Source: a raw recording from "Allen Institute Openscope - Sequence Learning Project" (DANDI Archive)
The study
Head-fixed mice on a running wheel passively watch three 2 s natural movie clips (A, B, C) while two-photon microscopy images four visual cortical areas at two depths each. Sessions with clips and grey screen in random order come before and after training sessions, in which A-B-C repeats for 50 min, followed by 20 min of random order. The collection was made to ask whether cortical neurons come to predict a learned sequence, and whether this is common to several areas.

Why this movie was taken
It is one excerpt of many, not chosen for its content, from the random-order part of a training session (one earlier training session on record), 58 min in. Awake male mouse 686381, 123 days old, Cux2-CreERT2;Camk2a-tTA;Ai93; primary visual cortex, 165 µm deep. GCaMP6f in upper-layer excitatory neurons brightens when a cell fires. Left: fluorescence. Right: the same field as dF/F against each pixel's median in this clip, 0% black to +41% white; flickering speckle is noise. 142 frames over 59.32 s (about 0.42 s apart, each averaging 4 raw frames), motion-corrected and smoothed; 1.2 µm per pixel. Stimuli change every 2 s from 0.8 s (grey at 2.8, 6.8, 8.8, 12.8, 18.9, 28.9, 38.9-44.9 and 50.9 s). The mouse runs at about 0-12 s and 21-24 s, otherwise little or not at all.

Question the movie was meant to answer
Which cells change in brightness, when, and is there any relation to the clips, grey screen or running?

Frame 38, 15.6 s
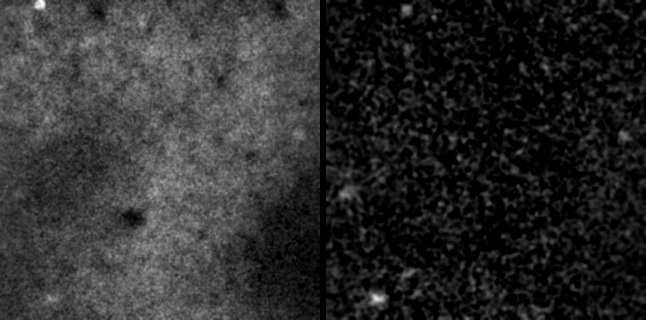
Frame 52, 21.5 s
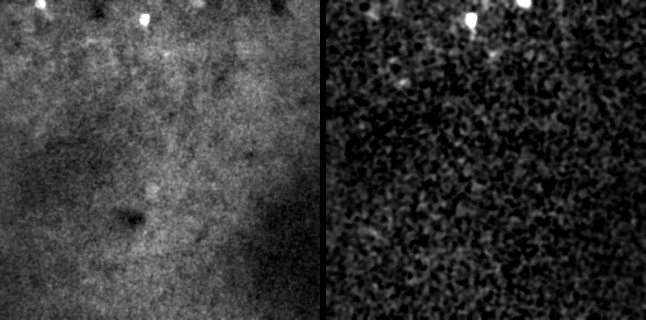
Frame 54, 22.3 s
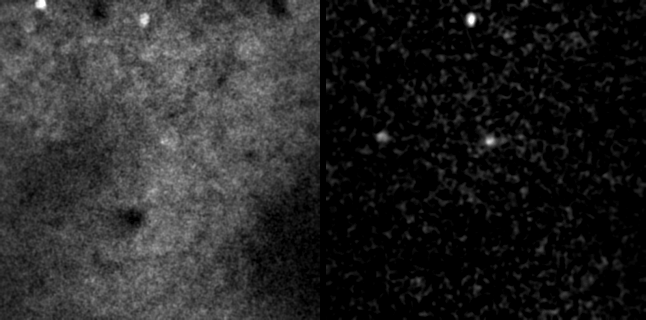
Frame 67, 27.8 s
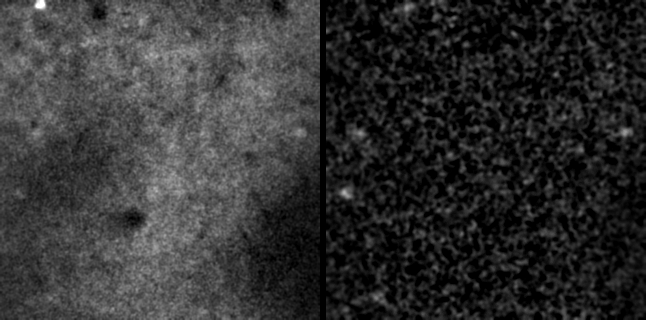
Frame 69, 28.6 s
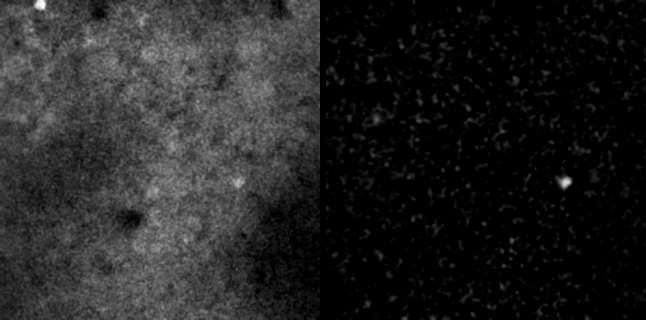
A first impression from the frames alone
B-onset responses look largest when B follows A, the trained order. The notes looked for expectation only as firing when B was absent. Ranking real B onsets by the preceding item gives another view. After A (frames 61, 113) the pair is very bright or bright. After C it is weak once (85) and moderate to strong once (142). After grey it is weak (37). After B it is nearly absent (65-66, 118-119). Inference: trained A-to-B facilitation, repeat adaptation, or low-level carry-over between clips would each alter these responses. There are only two A-to-B cases, and frame timing relative to onset varies.

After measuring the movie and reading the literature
B-clip neurons vary; trained-order boost not shown
Two visual-cortex neurons really do flash at the start of movie clip B, and their single brightest flash came when B followed A, but with only two such trials and an equally strong trial after clip C in one of the cells, nothing shows that the trained order boosts the response.

The deciding test, comparing these neurons before and after A-B-C training, cannot be run: no pre-training movie is available.

What is seen. Two neurons in this V1 field respond within about half a second of clip B's onset and not above threshold at any of 23 other onsets. Their largest response, at 24.9 s, follows A (0.58 and 0.44 dF/F). Both A-to-B trials exceed B after grey, the first B after C and both repeats in both cells.

What goes against a trained-order boost. There are two A-to-B trials. The last C-to-B trial is cut off by the end of the recording; over the span all trials share (0-0.84 s) it nearly equals the second A-to-B trial in one cell (0.28 against 0.31) and exceeds it in the other (0.54 against 0.37). Permutation gives p = 0.095, or 0.20 without repeats. One repeat called nearly absent reaches 0.18 in the first cell.

The same two neurons were re-found 14 days later (image correlation 0.77). The largest B response again follows A, but the other A trial is almost empty in one neuron, and the session gives p = 0.3-0.4. Pooled, p is about 0.04, or 0.08 without repeats. This is post hoc from two non-independent cells, and is the best evidence for the idea. In LM of this mouse, 0 of 4 B cells respond more after A than after C.

What is inferred. Variable response size is the simplest account: V1 movie responses with stable timing and unstable gain are published (PMC8397750). Weaker responses to immediate repeats may add, as in PMC12803279, but not all cells here agree. Running preceded the largest response in this movie but not in the later session. Carry-over from A cannot be separated from learning. None of these causes was tested.

Could processing have produced it? The flashes are soma-sized, survive local subtraction and recur in a second session, so projection or averaging did not create them. Their ranking is vulnerable: averaging four raw frames can change a brief peak 1.3-1.6-fold in simulation depending on timing, smoothing blends neighbours, and the one-minute excerpt both limits the trials and cuts off one.

Learned facilitation is therefore not shown and not excluded; a true doubling would be detected in under half of such data sets. Nothing new is established. Published signs conflict: no substitution error in PMC10849505, and larger responses to unexpected gratings in PMC9981605. The useful outcome is that these cells can be followed across sessions, so the full raw files could settle it.

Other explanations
1. Trained A-to-B facilitation (about 7%). For: the trials listed above. Against: the last C trial; c1's near-empty A-to-B trial in rec_16015074; among B-cell screen hits with both predecessors, 2 of 8 (c1, c2) favour A over C on average. In this movie hit 27 was best after grey and hit 31 flat; LM hits 9 and 11 were lower or equal after A (0.46 vs 0.30, 0.56 vs 0.55), and hits 16 and 28 fired after C (0.23, 0.30) and not after A. A screen of all clips gave trained minus grey -0.13 (14 of 29 positive) and minus other -0.17 (12 of 21), but includes noise-level cells.

2. Carry-over from A's last frames or the A/B cut, needing no learning (about 12%). For: c2 also fires within A and at a C onset in rec_16015074. Not separable from rival 1 without pre-training trials.

3. Adaptation to repeated B (contributor, about 50%; not exclusive). For: by peak the two B-to-B trials are the lowest two of seven here (by call-24 sum, lowest and third); LM hits 9 and 11 are lower on 4 of 4 repeats (0.11, 0.23 vs 0.46, 0.30; 0.21, 0.48 vs 0.56, 0.55). Against: c1's second repeat equals grey-to-B; LM hit 16's first repeat is higher (0.28 vs 0.23) and its activity drifts; irregular cells in rec_16015208 often fire more on repeats; grey-to-B followed at least 14 s without B and was still weak. Hits 9 and 11 were picked after seeing the data. LM hit 4 fires at 0.0-0.1 s, probably from the end of the first B, and was set aside.

4. Running (contributor, about 20%). For: the 24.9 s B follows a 28 cm/s bout; the third cell is larger in or after runs (0.63-0.89 vs 0.22-0.43). Against: in rec_16015074 the B nearest running is weak in c1, the largest B is at rest, and the third cell is large at rest.

5. Processing. Unlikely to create the flashes; can reorder their sizes (see full report).

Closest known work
All opened papers were read as passages, not in full.

NEAREST: PMC8397750 (opened): V1 L2/3 responses to repeated natural movies are brief episodes, stable in time and unstable in gain over weeks. Same: brief timed responses, varying size, re-found across sessions. Differs: one repeated movie, no sequence training. What is left as new: nothing demonstrated; only the untested idea that A boosts B.

PMC10849505 (opened): L2/3 V1, ABCD grating training; omission responses, no significant substitution error.
PMC12803279 (opened): V1; strong suppression on stimulus repetition, predictable B equal to random control.
PMC9981605 (opened): V1 GCaMP6f; larger gain to unexpected gratings, opposite in sign to the proposed boost.
PMC12696618 (opened): introduction describes V1 sequence potentiation (Gavornik and Bear 2014, original not opened), larger responses to a familiar sequence, the proposed sign; its own result in ACC favours familiarity.
PMC8967903 (opened): running correlates with V1 responses, with both signs among cells.
PMC8873261 (not opened; abstract): adaptation and locomotion gain in V1.

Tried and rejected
- Frame-count window of a check: it ended up to 0.2 s later for the last C trial than for the second A trial, exaggerating C, so it was replaced by an equal-time measure. The earlier statement that C exceeds A in both cells is withdrawn; it holds in c2 only.
- Running as the full cause: not upheld in rec_16015074.
- Adaptation as the full cause: leaves weak grey-to-B unexplained.
- Trained-predecessor screen of the five random-order movies: no positive mean, but many noise-level entries; weak evidence.
- Trained minus repeat in that screen was -0.24 (5 of 15 positive), which is against general repeat suppression.
- Matching the two V1 movies: image correlation 0.77 at shift (11, 8) px against at most 0.14 for the LM control.

